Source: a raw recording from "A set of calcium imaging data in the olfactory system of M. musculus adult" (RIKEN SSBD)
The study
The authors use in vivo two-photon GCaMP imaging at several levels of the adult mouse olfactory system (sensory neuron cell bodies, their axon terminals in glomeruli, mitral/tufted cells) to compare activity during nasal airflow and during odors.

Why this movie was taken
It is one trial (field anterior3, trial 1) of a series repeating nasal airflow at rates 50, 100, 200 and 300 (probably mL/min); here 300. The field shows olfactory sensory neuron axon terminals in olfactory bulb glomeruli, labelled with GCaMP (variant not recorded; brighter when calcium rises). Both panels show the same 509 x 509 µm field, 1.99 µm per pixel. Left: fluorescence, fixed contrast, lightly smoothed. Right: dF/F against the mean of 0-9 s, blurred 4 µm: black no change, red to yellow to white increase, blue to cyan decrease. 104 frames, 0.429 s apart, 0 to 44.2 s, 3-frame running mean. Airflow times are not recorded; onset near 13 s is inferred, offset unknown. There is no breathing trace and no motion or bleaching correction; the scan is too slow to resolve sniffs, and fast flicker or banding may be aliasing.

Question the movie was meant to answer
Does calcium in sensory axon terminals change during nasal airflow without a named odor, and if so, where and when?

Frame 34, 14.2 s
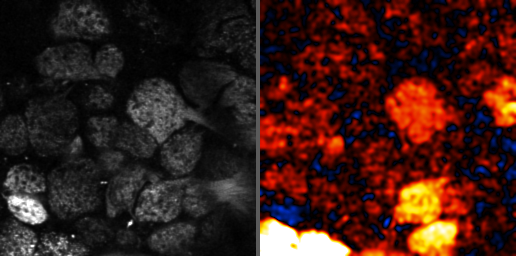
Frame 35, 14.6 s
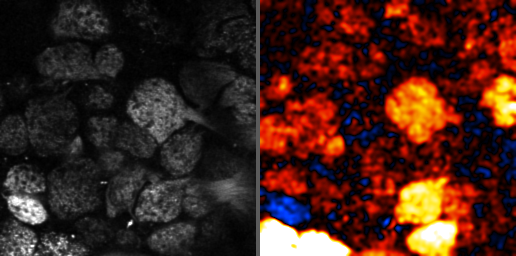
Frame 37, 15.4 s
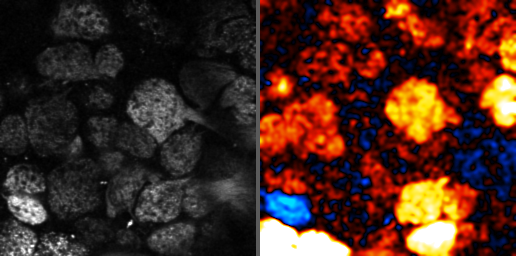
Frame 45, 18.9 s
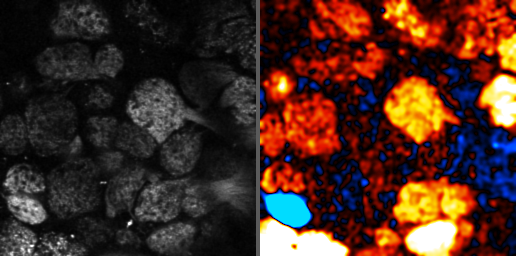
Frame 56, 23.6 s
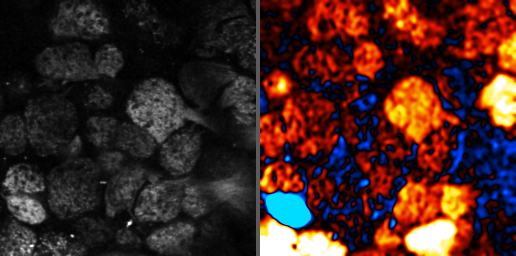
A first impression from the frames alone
A tonically bright receptor type loses calcium during airflow, perhaps because flow washes away an odor that normally drives it. Seen: this glomerulus dips as a filled patch from about 14.2 s, goes off scale low by about 16.7 s and visibly dims in raw fluorescence. It starts to recover around 24.5 s, as the responders fall, and needs more than ten seconds to approach baseline. The touching glomerulus gains meanwhile, so the border is sharp. Known: sensory neurons of some receptor types fire tonically, and bulb interneurons can inhibit sensory terminals. Inference: besides silencing in the nose or presynaptic inhibition, a third idea is wash-out. The receptor type may be bright at rest because an ambient or self-produced odor keeps it active, and delivered air dilutes that odor. Slow re-accumulation would then explain the slow recovery, and faster flow would deepen the fall, as the notes report from the repeats. High expression alone could also explain the resting brightness.

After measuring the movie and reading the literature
Airflow dims one bright smell-input glomerulus
In 6 of 6 airflow trials of one field in a mouse's smell centre, a single unusually bright cluster of smell-nerve endings lost 23 to 42 percent of its calcium-dependent glow, more at faster flow; why it does so could not be tested.

The tests that would settle the cause (scrubbed air, zero flow, cell-body imaging, GABA-B/D2 block) cannot be run on these files. What follows is a firm observation with an open mechanism.

At fast flow most glomeruli in this field brighten. One, the brightest at rest, does the opposite. In the main movie it starts to fall at about 14 s, reaches -43% at 23.6 s and is within 5% of baseline by 33 s. The loss fills the glomerulus and scales with each pixel's resting brightness. Drift of about 0.65 px and simulated blur explain at most 4%. No duplicated frames were found, and the largest baseline excursion is about 3%. Averaging three frames blurs the timing slightly but cannot create the dip.

The dip occurs in 6 of 6 trials and deepens with flow: -23% at 50, -27 and -28% at 100, -36% at 200, -41 and -42% at 300. This is one glomerulus in one field, so nothing is claimed for receptor types in general. The touching neighbour gains in only 3 of 6 trials and falls in the three slow-flow ones. There a weaker decrease covers much of the field, and the bright glomerulus exceeds the 5th percentile of other tissue by only 7-13 points, against 31-36 at fast flow. A common decrease, hidden by excitation at high flow, is possible but unproven.

What causes it? A loss of drive in the nose is my leading reading at about even odds. In its favour, at 50 the adjacent responder adapts from 255 to 20% while the dip deepens from -15 to -24%. Against it, recovery begins exactly when the responders fall in 6 of 6 trials, and the field-wide dips also fit lateral presynaptic inhibition. Wash-out of an odor is only one peripheral route: the fall is no faster at high flow, and recovery (tau about 4 s) is no slower than the strong responder's own decay (6-9 s), so slow re-accumulation is not required.

The idea is not new. Short and Wachowiak (PMC6597857) saw clean-air inhalation suppress 3 of 72 sensory-input glomeruli and proposed that it removes odors produced within the nose. A 2026 study finds glomerulus-specific resting activity with little ambient-odor contribution (PMC13116878). The probable source paper, Iwata et al. 2017, could not be read and may plot this glomerulus.

What remains new is a sustained, flow-graded decrease: a new case of a published kind.

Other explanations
1. PRESYNAPTIC INHIBITION OF TERMINALS BY BULB INTERNEURONS (GABA-B/D2), about 35%.
For: known circuit; very active glomeruli touch it; at 100 and 50 the upper neighbour, the lower-right glomerulus (-10 to -18%) and the tissue median (-4 to -5%) dip too; recovery begins when responders fall in 6 of 6.
Against: the dip deepens while the neighbour's drive adapts, in 6 of 6 (correlation -0.88 to -0.98; both are monotonic, so this shows divergence only). Raw depth varies 1.8-fold while plateau drive in resp2 varies about 14-fold; after subtracting the field dip the range is about 5-fold, so this argument is weak. Slow or saturating inhibition could fit.

2. OPTICAL, FOCUS OR BLOOD-FLOW CHANGE, about 5% as the main cause.
For: dark tissue beside it loses 11-16%, the right edge 5-14%, and there is a small shift.
Against: simulations give at most 4%; in 300_1, 300_3 and 200_3 other tissue does not show it (5th percentile -5 to -8%); texture is kept. It could supply up to about 10-15 points, which matters most at 50 and 100.

3. INVERSE AGONISM OR CONTAMINATION IN DELIVERED AIR (inside the peripheral 50%).
For: odor-inhibited sensory neurons are a published class (titles seen in a check, not read), and the long lower-left response could be to an odor. Untested.

4. HIGH EXPRESSION ALONE could explain resting brightness, not a 42% reversible fall.

5. BREATHING CHANGE, AROUSAL OR OTHER, about 10%: no breathing trace.

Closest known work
NEAREST, OPENED: PMC6597857 (Short and Wachowiak 2019).
Same: sensory terminals imaged with GCaMP6f; clean-air inhalation suppressed 3 of 72 glomeruli. They call it, to their knowledge, the first report of inhalation alone driving suppression, and propose that odor from the animal's own nasal cavity drives basal activity and is transiently removed by each inhalation of clean air. This is the wash-out idea itself.
Differs, and left as new here: flow grading and a sustained ~10 s dip, in one glomerulus over 6 trials.

PMC13116878 (basal activity map 2026; opened).
Same: glomerulus-specific resting calcium sustained by endogenous and airflow-driven firing and, to a small extent, ambient odor; some glomeruli slightly rose or fell across its clean-air and odor manipulations.
Differs: Twitch-2B; 300 mL/min clean air gave no significant group change, which weakens ambient odor as a general driver.

PMC7335155 (Zak 2020; opened): inhibitory responses more easily detected in glomeruli than cell bodies; GABA-B/D2 control of terminals named as an alternative. Odors, not airflow.

PMC7378796 (opened): sensory inputs lock to sniffs; no sustained suppression in the passages read.

PMC9352350 (opened): nothing relevant in the passages read.

PMC7443284: could not be opened.

PMC3027679 (nasal flow and bulb odor response in rat): abstract only, a check.

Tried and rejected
- Drift or defocus as the cause: simulated shift and blur give at most 4%.
- Bleaching: rejected by full recovery.
- Clipping as an exaggeration: rejected; clipped pixels were excluded and an eroded core agrees within about 1 point.
- Projection, averaging or excerpting: single-plane movie, full 44 s, no projection or duplicated frames. The 3-frame mean and 8-bit compression blur timing by about a frame but cannot make a 10 s dip; display colour saturates at -20%, so depth was taken from the gray panel.
- Neighbour gain as a general feature: rejected, 3 of 6 gain and 3 of 6 fall.
- Slow recovery as evidence of re-accumulation: not needed.
- Uniqueness: holds in 3 of 3 trials at 200-300 (no other patch above 120 px below -12%) but fails in 3 of 3 at 50-100, where two or three others do; at 50 the lower-right patch is almost as deep by this map (-17 against -21%).
- My first argument that dip depth is nearly independent of neighbour drive: weakened by subtracting the field dip.

